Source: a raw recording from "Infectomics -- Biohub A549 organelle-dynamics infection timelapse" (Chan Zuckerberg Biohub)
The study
Live human A549 lung adenocarcinoma cells carrying a fluorescent organelle reporter are filmed on a combined label-free and light-sheet microscope, with or without virus, to build a collection on organelle dynamics during infection. With this marker there are 8 uninfected fields (wells B1, B3) and 8 dengue fields (wells B2, C2).

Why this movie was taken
It is one field of well B2, given dengue virus at MOI 5; nobody selected it for an event. Top panel: light-sheet fluorescence, green = G3BP1, a cytosolic protein that can gather in stress granules. A viral sensor (magenta) is listed, but this well shows only background there, so no channel reports which cells are infected. Bottom panel: label-free phase of the same field, one plane. 125 frames, 10 min apart, 4.5 to 25.17 h after infection (taking the archive's time as the first frame); 0.177 µm per pixel. Fluorescence is a projection that may not span the cells' whole depth, shown with gamma 0.7 and fixed contrast; the brightest parts can saturate. Bleaching, drift and focus are uncorrected. Other fields of this well may overlap it.

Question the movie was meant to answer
Over this period after adding dengue virus, do the distribution and brightness of G3BP1 and the shape and number of the cells change or stay the same, and in which cells?

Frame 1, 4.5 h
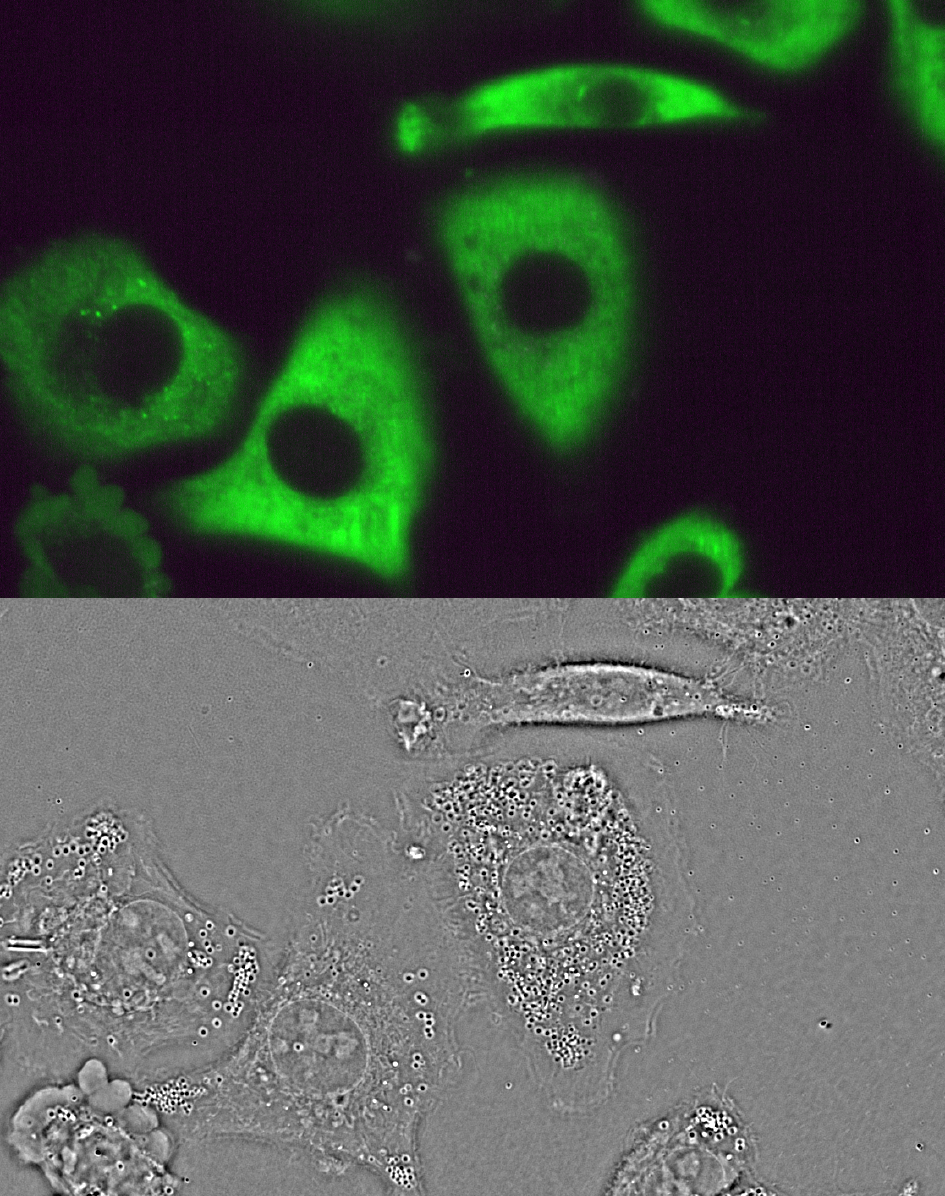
These are A549 lung epithelial cells carrying a G3BP1 reporter. G3BP1 is an RNA-binding protein that normally stays dispersed in the cytosol. When translation initiation stalls, for example through eIF2α phosphorylation, free mRNA accumulates and G3BP1 links it into stress granules. Dengue makes its proteins and copies its RNA at the ER, producing double-stranded RNA that can trigger this response through PKR, yet in other work it often blocks granule assembly, and its noncoding RNA can bind G3BP1. The movie asks which outcome occurs, and in which cells.

At 4.5 h, entry and early translation would be expected, but nothing here identifies infected cells. Most cells look unstressed: G3BP1 fills the cytoplasm smoothly and is excluded from round, intact nuclei with visible nucleoli. The leftmost spread cell differs, with small G3BP1 puncta near its nucleus and through the cytoplasm; these could be small stress granules or reporter aggregates. G3BP1 level also varies from cell to cell. One spread cell is packed with refractile granules, probably lipid droplets or lamellar body-like vesicles, while a spindle-shaped neighbour is narrow and thick. At the lower left corner, a dim cell is covered in large blebs around an intact, G3BP1-excluding nucleus. It may be starting to die, or it may be alive with a persistently blebbing cortex; either would be early for dengue to be the cause.

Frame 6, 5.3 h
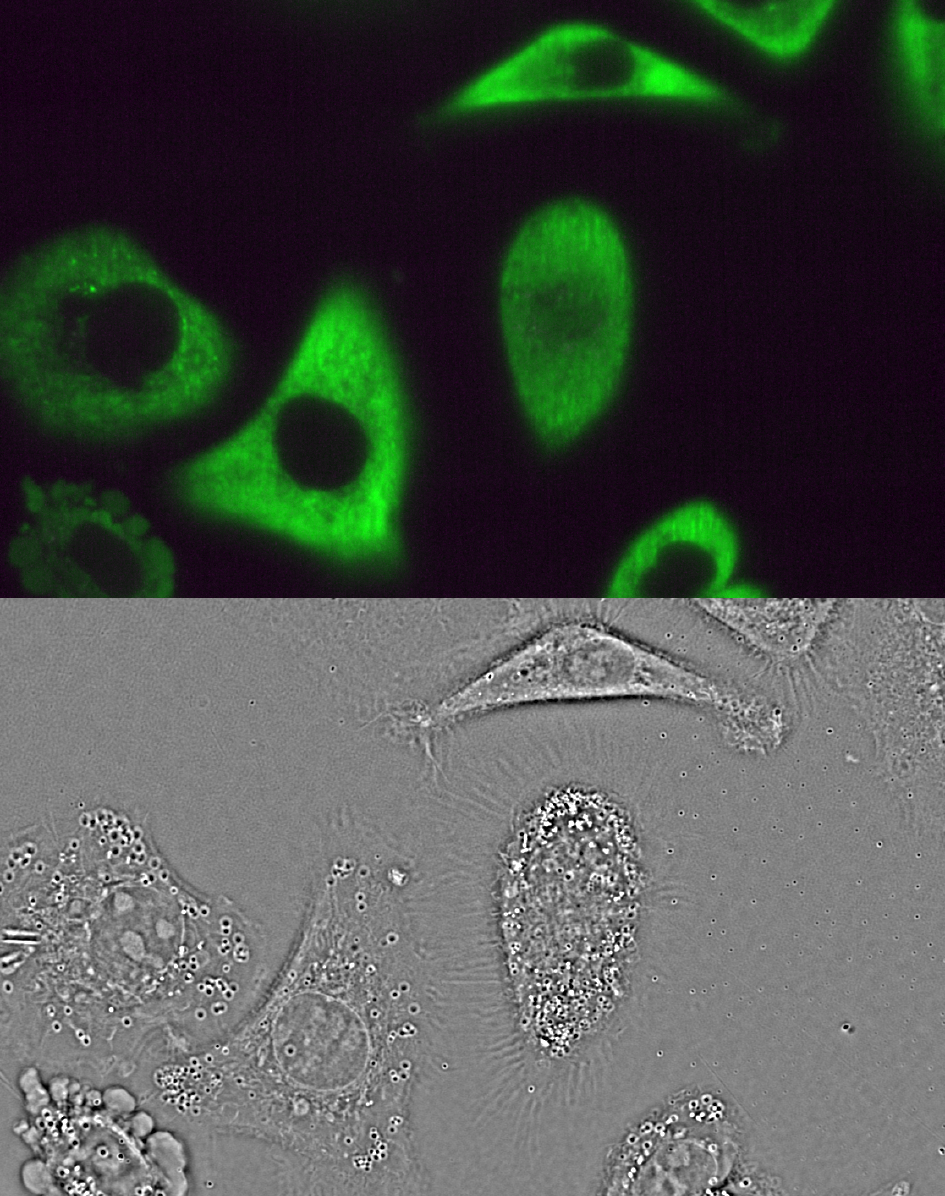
The granule-rich cell is entering mitosis. It first pulls in its flat margins and rounds up, leaving radial retraction fibres that should keep it tethered to the substrate. Then, between 5.2 and 5.3 h, G3BP1 floods the formerly dark nuclear region and the nuclear outline disappears in phase, so the nuclear envelope has probably broken down, plausibly under CDK1 control. The faint dim centre may be condensed chromosomes excluding cytosol. The smooth, unblebbed outline argues against apoptosis. G3BP1 stays diffuse, so this redistribution reflects the cell cycle rather than stress granules.

The spindle-shaped cell retracts its trailing tip and becomes triangular while extending ruffled ends, as a motile cell would. The leftmost cell keeps its sparse perinuclear puncta without clear growth, so no stress response is building. The dim corner cell still reshapes its blebs, suggesting its actomyosin cortex remains active and it has not yet lysed. No change here can be tied to dengue.

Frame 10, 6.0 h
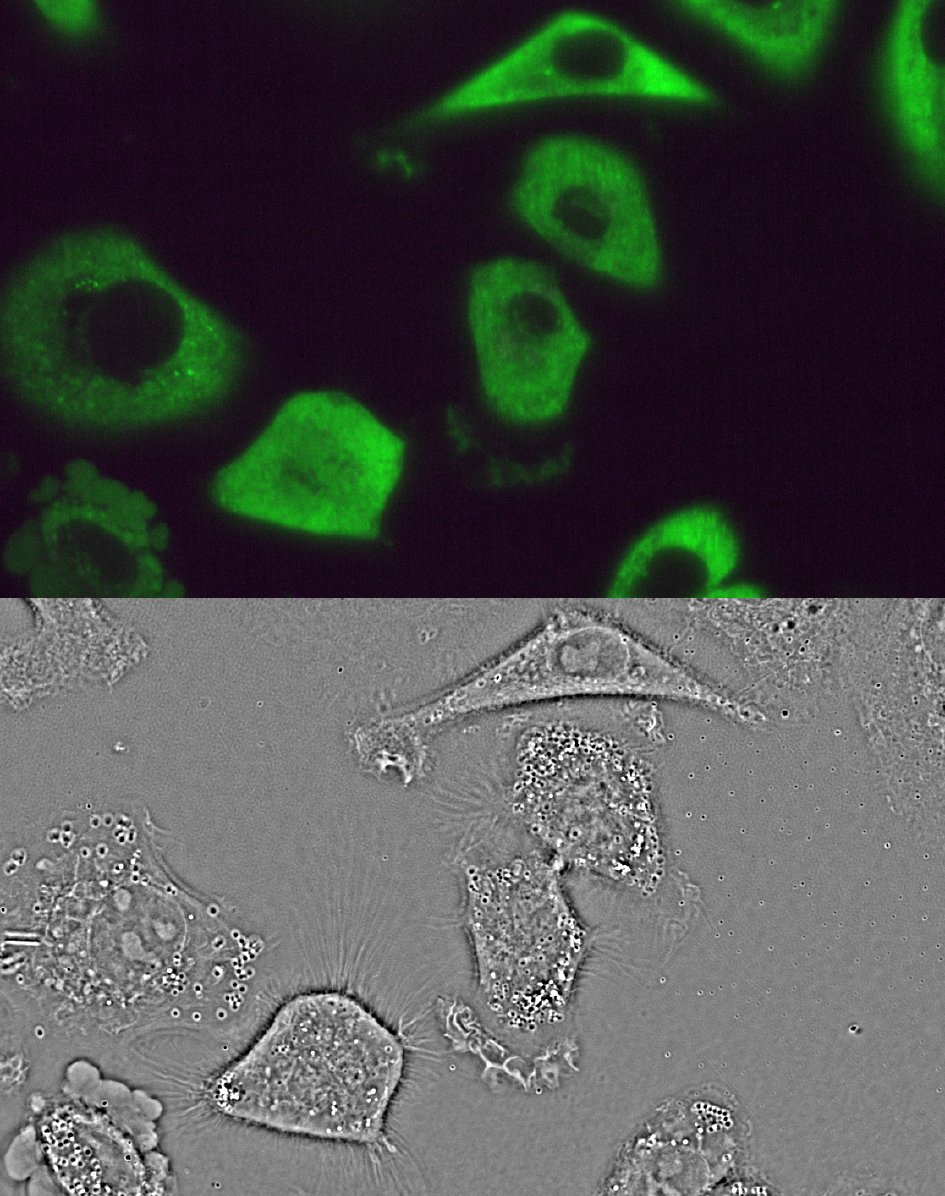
The granule-rich cell completes a normal-looking division, confirming mitosis rather than death. It is round by 5.5 h, and at 5.7 h two parallel dark bands in the G3BP1 signal are probably anaphase chromosome sets excluding cytosol. By 5.8 h a furrow, presumably an actomyosin ring, has pinched between them. Both daughters then flatten and spread within about 10 min, with ruffles at the outer side of the lower one. G3BP1 is again excluded from a compact region in each, so nuclear envelopes are probably re-forming. A refractile spot between them is likely the midbody, so abscission may be unfinished.

The large triangular neighbour now follows: its nuclear outline in phase fades by 5.8 h while G3BP1 is still excluded, then G3BP1 enters as the cell retracts onto retraction fibres by 6.0 h, suggesting envelope breakdown.

G3BP1 forms no obvious granules in either dividing cell, and the leftmost cell's puncta persist without clear growth. These cells can still cycle, but their infection status is unknown.

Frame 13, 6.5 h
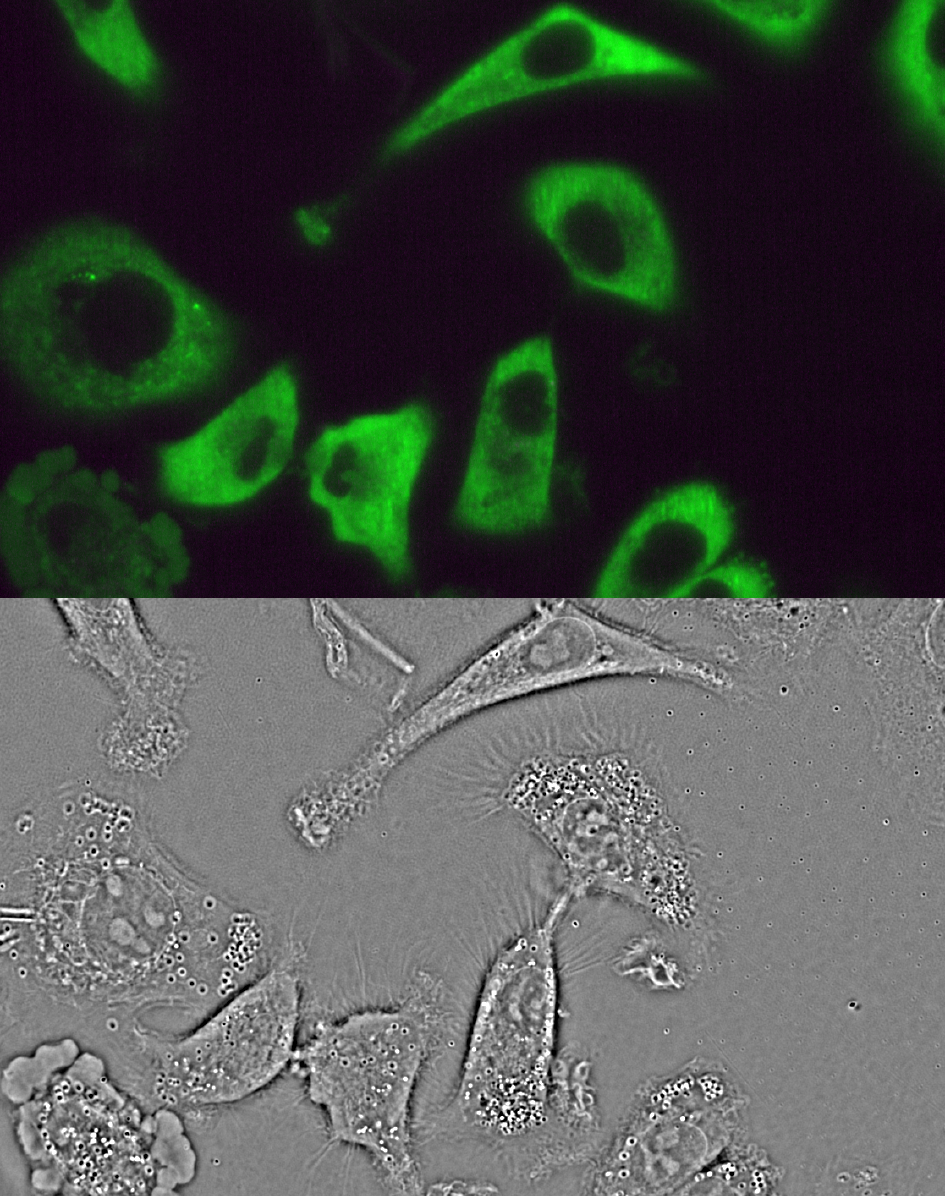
The triangular cell completes mitosis, the second apparently normal division here. By 6.2 h a narrow band in its centre excludes G3BP1, probably chromosomes at metaphase. At 6.3 h two such bands lie either side of a furrow, while blebs erupt mainly at the outer ends. In other cells, polar blebbing releases cortical pressure as the equator contracts, so this need not mean death. Indeed, by 6.5 h the blebs are gone and two spreading daughters exclude G3BP1 from compact, irregular nuclei. A refractile junction, probably the midbody, still links them.

The earlier daughters crawl apart but stay joined by a lengthening bridge, so abscission remains unfinished. Their nuclei enlarge and nucleolus-like bodies reappear, consistent with chromatin decondensing and nuclear import resuming.

The spindle-shaped cell extends its ruffled end, suggesting protrusion there. G3BP1 stays diffuse in the dividing cells; the leftmost cell's few puncta flicker without sustained growth. Stress granule assembly is therefore not spreading, though infection remains unknown.

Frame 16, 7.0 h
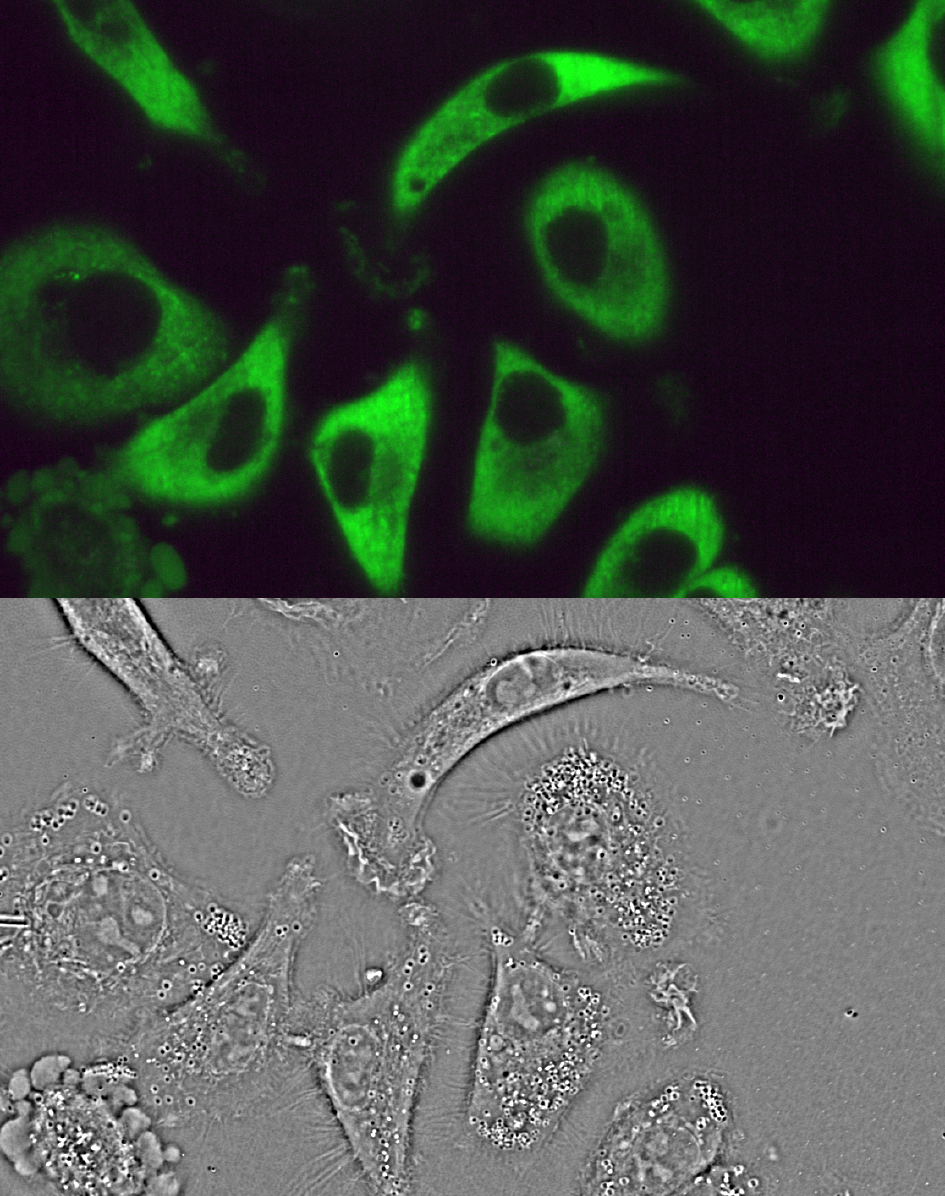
Both sister pairs are now rebuilding interphase cells. In the younger pair, the compact, irregular spaces that excluded G3BP1 at 6.5 h become smooth ovals by 6.7 h and then enlarge, while nuclear outlines and nucleoli return in phase. This fits sealed envelopes, nuclear import and chromatin decondensing. Both sisters also extend ruffle-tipped processes, but their refractile midbody junction persists. The older pair's taut bridge is intact at 6.8 h and no longer continuous at 7.0 h, so abscission has probably occurred, leaving stubs.

The spindle-shaped cell stretches a thin process to, or almost to, a younger daughter at 6.7 h, withdraws it by 6.8 h, then spreads a broad ruffled front. Contact-triggered retraction is possible, though ordinary protrusion cycling would look similar. A round body near that front excludes G3BP1, perhaps a macropinosome or other vacuole.

G3BP1 stays diffuse in the daughters, and the leftmost cell's puncta remain few. Recovery from mitosis proceeds without visible stress granule assembly.

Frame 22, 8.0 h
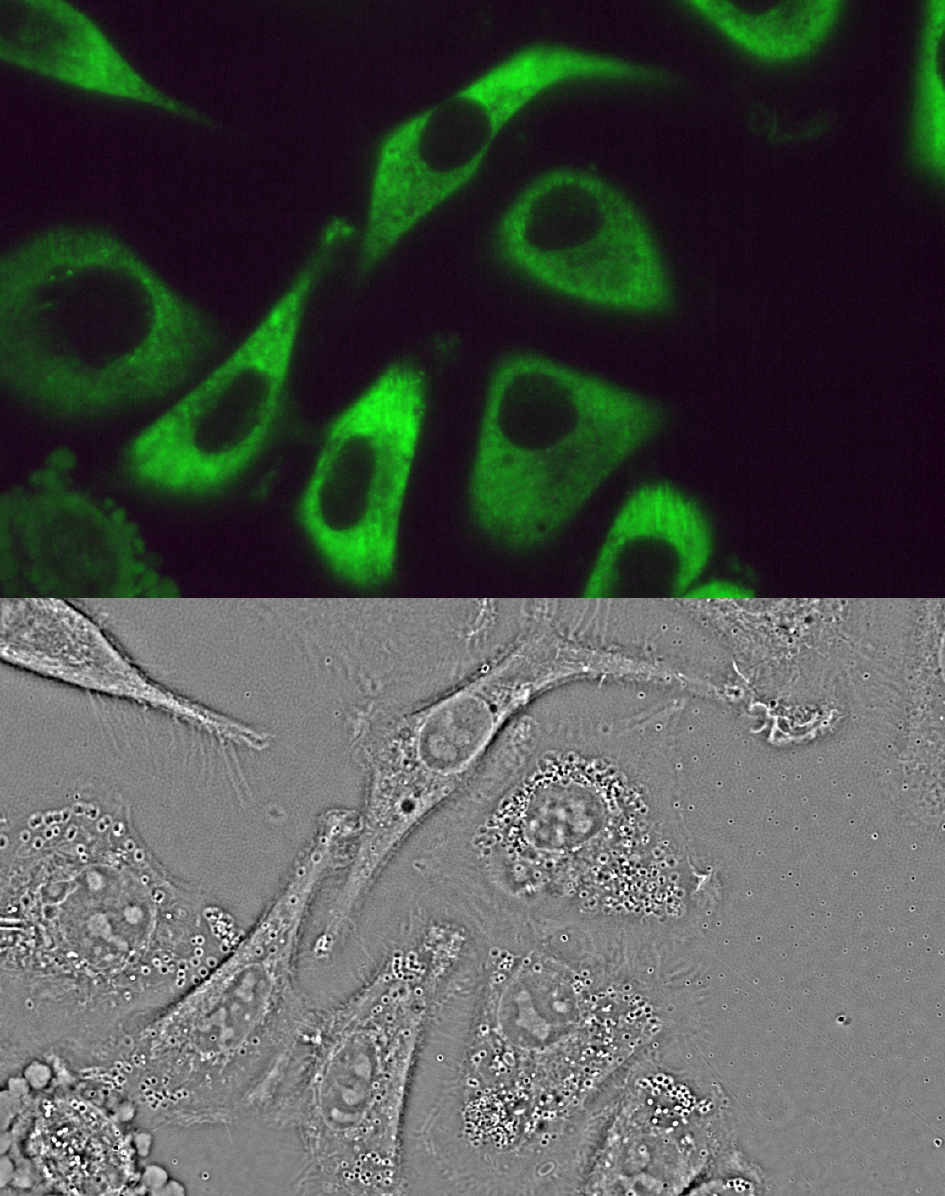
Several cells are reorganising which end protrudes. The upper-left cell's ruffled front peaks at about 7.3 h, then collapses into a thin tail fringed by retraction fibres as the body withdraws, consistent with polarity reversal. The spindle-shaped cell likewise replaces its broad front with a tapering process after the younger left daughter's extension reaches its flank. Contact inhibition, with Rac-driven protrusion suppressed locally, is plausible; the ruffle now at its opposite tip fits repolarisation, but might belong to a neighbour. Its vacuole shrinks, supporting a macropinosome without proving it.

The older sisters flatten and widen, with large nuclei and clear nucleoli, as expected in early G1; their dimmer G3BP1 may partly reflect thinner cytoplasm. The younger pair keeps a faint strand and a refractile junction, so abscission still appears incomplete.

G3BP1 remains diffuse. Bright specks in the left daughter's tip coincide with ruffles, so folded cytoplasm is likelier than stress granules, and the leftmost cell's puncta have not multiplied.

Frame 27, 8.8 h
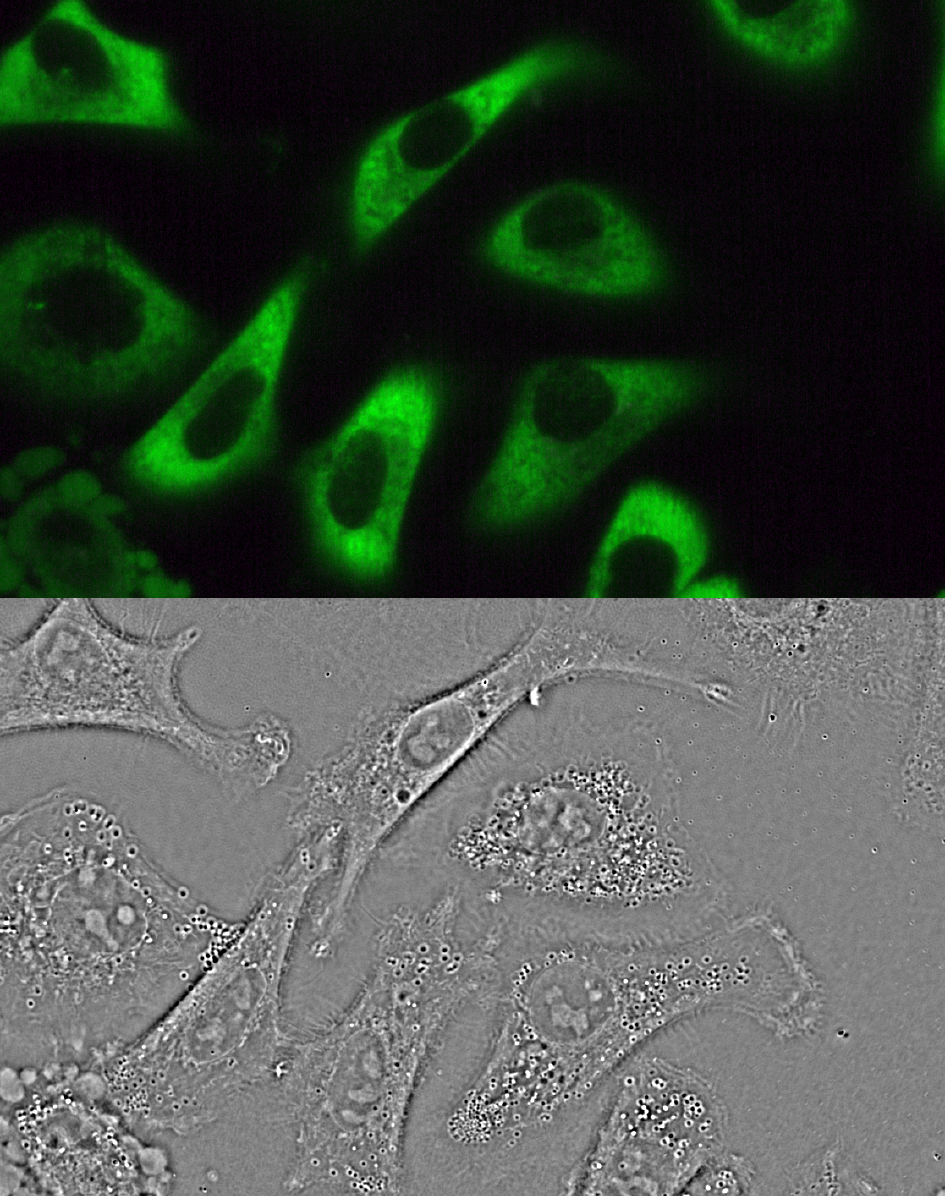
The lower of the older sisters now becomes migratory. A ruffled sheet in the open space beside the pair shifts position at 8.2–8.5 h, its owner unclear. By 8.7 h this sister clearly leads with a broad ruffled lamella, refractile granules move into the new process, and its opposite end narrows to a tail. Actin-driven protrusion with rear contraction is probable.

The upper-left cell loses its thin tail between 8.2 and 8.3 h, probably as adhesions release, then re-enters the field with several processes, one ruffled. The polarity reversal I proposed was therefore brief or incomplete. The spindle-shaped cell's far process thins to a non-ruffling tip, while ruffles peak at 8.7 h where its other end meets the left younger daughter.

G3BP1 brightens in those ruffles, then fades by 8.8 h, favouring folded cytoplasm over granules. It stays diffuse elsewhere, the leftmost cell's puncta remain few, and the corner cell's blebs coarsen. The younger sisters' refractile junction persists.

